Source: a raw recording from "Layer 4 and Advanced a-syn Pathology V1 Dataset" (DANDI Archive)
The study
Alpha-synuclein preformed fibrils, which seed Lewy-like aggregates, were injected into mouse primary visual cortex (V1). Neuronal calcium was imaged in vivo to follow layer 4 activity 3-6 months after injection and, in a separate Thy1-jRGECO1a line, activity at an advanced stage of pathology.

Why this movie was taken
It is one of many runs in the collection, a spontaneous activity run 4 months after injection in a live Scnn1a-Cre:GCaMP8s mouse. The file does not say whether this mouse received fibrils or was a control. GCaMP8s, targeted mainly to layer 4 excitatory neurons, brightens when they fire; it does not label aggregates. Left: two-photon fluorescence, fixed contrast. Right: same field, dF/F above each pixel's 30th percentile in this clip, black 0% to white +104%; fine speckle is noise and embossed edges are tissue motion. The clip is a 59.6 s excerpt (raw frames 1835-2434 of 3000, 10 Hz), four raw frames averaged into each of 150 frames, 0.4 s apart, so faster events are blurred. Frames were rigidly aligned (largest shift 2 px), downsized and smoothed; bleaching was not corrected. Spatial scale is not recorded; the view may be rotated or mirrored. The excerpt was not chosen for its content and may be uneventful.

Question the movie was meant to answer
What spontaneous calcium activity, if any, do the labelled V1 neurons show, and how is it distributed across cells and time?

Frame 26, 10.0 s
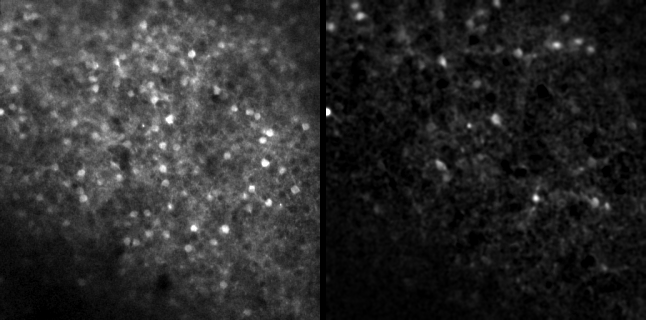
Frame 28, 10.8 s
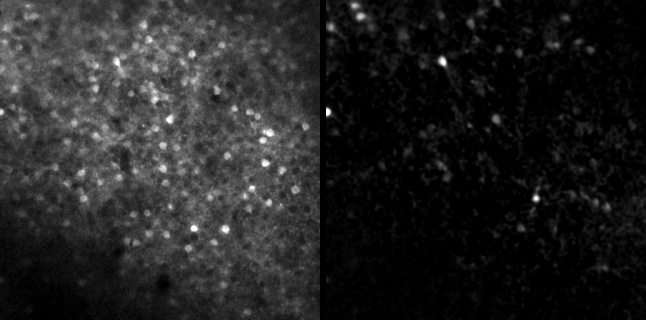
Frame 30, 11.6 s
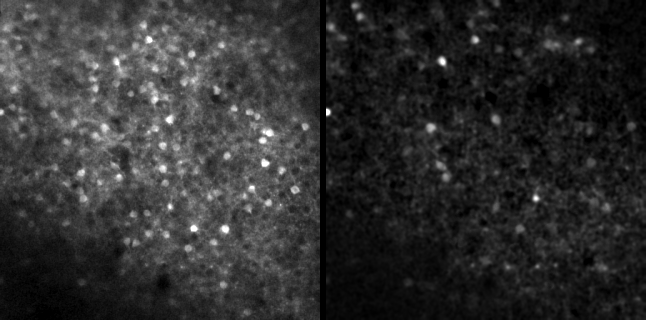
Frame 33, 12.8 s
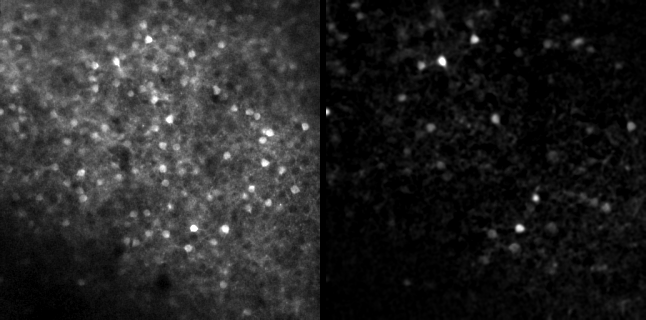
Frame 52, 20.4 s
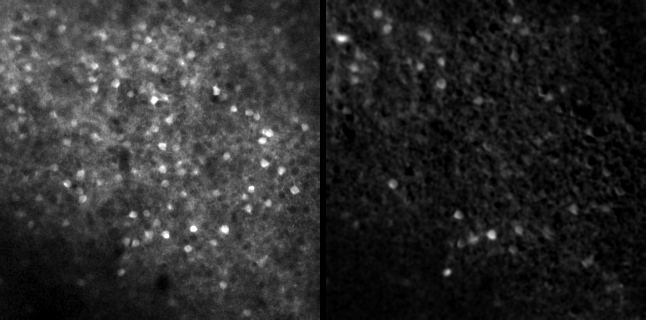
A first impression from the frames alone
An ordered sequence of neurons appears to replay about 39-42 s later. Seen: after the quiet period near 6.8-7.2 s, the upper-corner and border cells are active (6.8-10 s). The row of bodies follows (10-11.6 s), then an upper neuron (11.6-13.6 s), then the adjacent pair (13.6-16.8 s), with the horizontally elongated corner signal at 15.2-20.4 s. After the second quiet period (47.6 s) the same locations light in much the same order: corner and border cells at 49.2-49.6 s, row at 49.6 s, upper neuron at 50.8-52.4 s, adjacent pair at 54.4 s, corner signal by 57.2 s. Weak co-active cells match too: the 15.2 and 54.4 s close-ups share about five somata, and 13.6 and 52.4 s share about four. The notes compared single frames and treated the turnover as scattered, so they do not describe order at a common lag. Inference: this could be replay of an intrinsic sequence, a slow behavioural or arousal cycle, or an unlisted repeating visual input during a nominally spontaneous run. The match is partial: the vessel-side neuron of 6.0-6.8 s does not return strongly, and the small neuron with a process returns at most weakly. Only about 20 s of overlap exists at this lag, and it was noticed after the fact.

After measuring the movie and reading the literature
Visual cortex neurons seem to repeat a sequence
In one of six one-minute recordings of mouse visual cortex, scattered neurons brightened one after another over about 14 seconds and did so again in a similar order about 40 seconds later, but with only one repeat neither its cause nor its regularity is known.

The reader's observation holds as a description of one clip; its cause cannot be told. Of six one-minute clips, one shows an ordered pass of activity that recurs once.

The population pattern returns after 41.2 s (r = 0.31; 0.25 from 201 somata). To separate order from a shared state, I removed each cell's mean in 5.6-19.6 s and 46-60 s. Forward similarity is 0.45, reversed -0.11, and shuffled identities reach 0.13. Of 201 cells, 53% correlate above 0.5 with themselves across passes, against 22% of mismatched pairs. Peak order agrees at rho 0.40 in 110 cells and 0.68 in the 45 strongly modulated ones. Phases are mixed in space.

Several results weaken this. Shuffling cells independently destroys their shared slow signals, so I added a stricter null that keeps them. There the stripe has p = 0.017, uncorrected for six clips, and forward match p = 0.023 or 0.153 depending on the surrogate. Abrupt onsets alone show no significant order in 34 cells. The repeat is partial: about 40% of cells are active in both passes, and some of the brightest in only one.

Both passes follow tissue motion and a dip in whole-field fluorescence, at 7.2 and 47.6 s. This suggests an arousal or behavioural cycle, my leading but untested reading (about 40%). Its prediction failed elsewhere: 1 of 15 pairs of post-motion windows across the clips exceeded its 95th percentile, and a bout at 20-23 s matched weakly. Pupil, running and screen records are missing, so behaviour and hidden visual input cannot be tested.

Processing matters too. Averaging four frames blurs onsets but cannot create a 40 s recurrence. The 30th-percentile baseline affects only the right panel; I used the left. Rigid alignment leaves small shifts that also recur at 40.4 s, and no focus correction exists. Regressing shifts leaves 0.32; adding brightness leaves 0.17. Against drift as the whole cause, 59 of 172 high-contrast cells vary under 6%, and 97% of the 60 most modulated rise faster than they fall. Excerpting leaves only about 1.5 cycles, so periodicity is not established.

The nearest paper opened reports minute-scale sequences in entorhinal cortex and none in 19 visual cortex sessions. Shorter arousal-linked cascades are known in forebrain including V1. What is left as new is a single recurrence at about 40 s in one V1 field. Treatment is unknown, so nothing follows about synuclein. The full 300 s run, with stimulus and pupil logs, is the decisive test.

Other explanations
1. Chance return of a few shared slow signals: about 20%. For: p 0.017 uncorrected across six clips, p 0.153 in one forward test, two components carry the stripe, noticed after the fact. Against: per-cell order and half-field consistency.
2. Tissue motion or focus drift: about 15% as main cause. For: sub-pixel shifts recur at 40.4 s (r 0.45 and 0.79); abrupt-onset order not significant; non-soma pixels carry the stripe (0.17-0.19); eight shift regressors explain 27% of trace variance and cut 0.45 to 0.32; with brightness too, 0.17 (null 0.06). A reversed match of 0.25 at 9.6/40.8 s shows some retracing. Against: 59 of 172 high-contrast cells vary under 6%; 97% of the 60 most modulated rise faster than they fall. The steadiest quarter shows little stripe (0.07 vs 0.35), but low-variance cells must carry less signal, so this is weak.
3. Unlisted repeating image or light: about 15%. For: near-equal dips and lag. Against: labelled spontaneous, no retinotopic order. Untestable here.
4. Intrinsic ultraslow sequence: about 9%. For: forward loop. Against: about 1.5 cycles, coincident motion, absent in five clips.
5. Duplicated frames: below 1%. Frame differences are continuous and several cells do not repeat.

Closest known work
Nearest, PMC10781645 (opened at passages): minute-scale oscillatory sequences in medial entorhinal cortex. Same: slow cell-by-cell order, two-photon, tens of seconds. Differs: many cycles in darkness on a wheel; 0 of 19 visual cortex sessions had oscillatory sequences, although some visual cells were ultraslow and periodic.
PMC12021030 (opened at passages): quasi-periodic arousal-linked spiking cascades across mouse forebrain including V1. Same: repeated neuron order. Differs: 3-10 s intervals, about 5.6 s long, Neuropixels, abolished by locomotion.
PMC5030095 (opened at passages): V1 layer 2/3 and 4 locomotion responses depend on context; passages read do not describe ordered slow latencies.
PMC8853659 (opened at passages): human MEG around pupil changes; not cellular.
PMC6458908 (abstract only): infraslow spiking and arousal in mouse prefrontal cortex.
PMC8643497 (abstract only): cortical dysfunction after alpha-synuclein seeding.
Left as new: a single recurrence, about 40 s later, of an about 14 s order in one V1 field.

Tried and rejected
Movement-offset locking in six clips: not supported, 1 of 15 pairs above the 95th percentile.
Stripe of rise events: barely above null and smoothing-dependent. Order of abrupt onsets: not significant.
Component removal: does not separate sequence from slow shared signal, since one loop occupies two components.
Retinotopic sweep: not supported.
20-23 s as a third pass: weak at best.
Same cells in other clips: fields did not register.
Grating clip's best pair (0.32 at 20 s lag, null 0.25) not pursued.

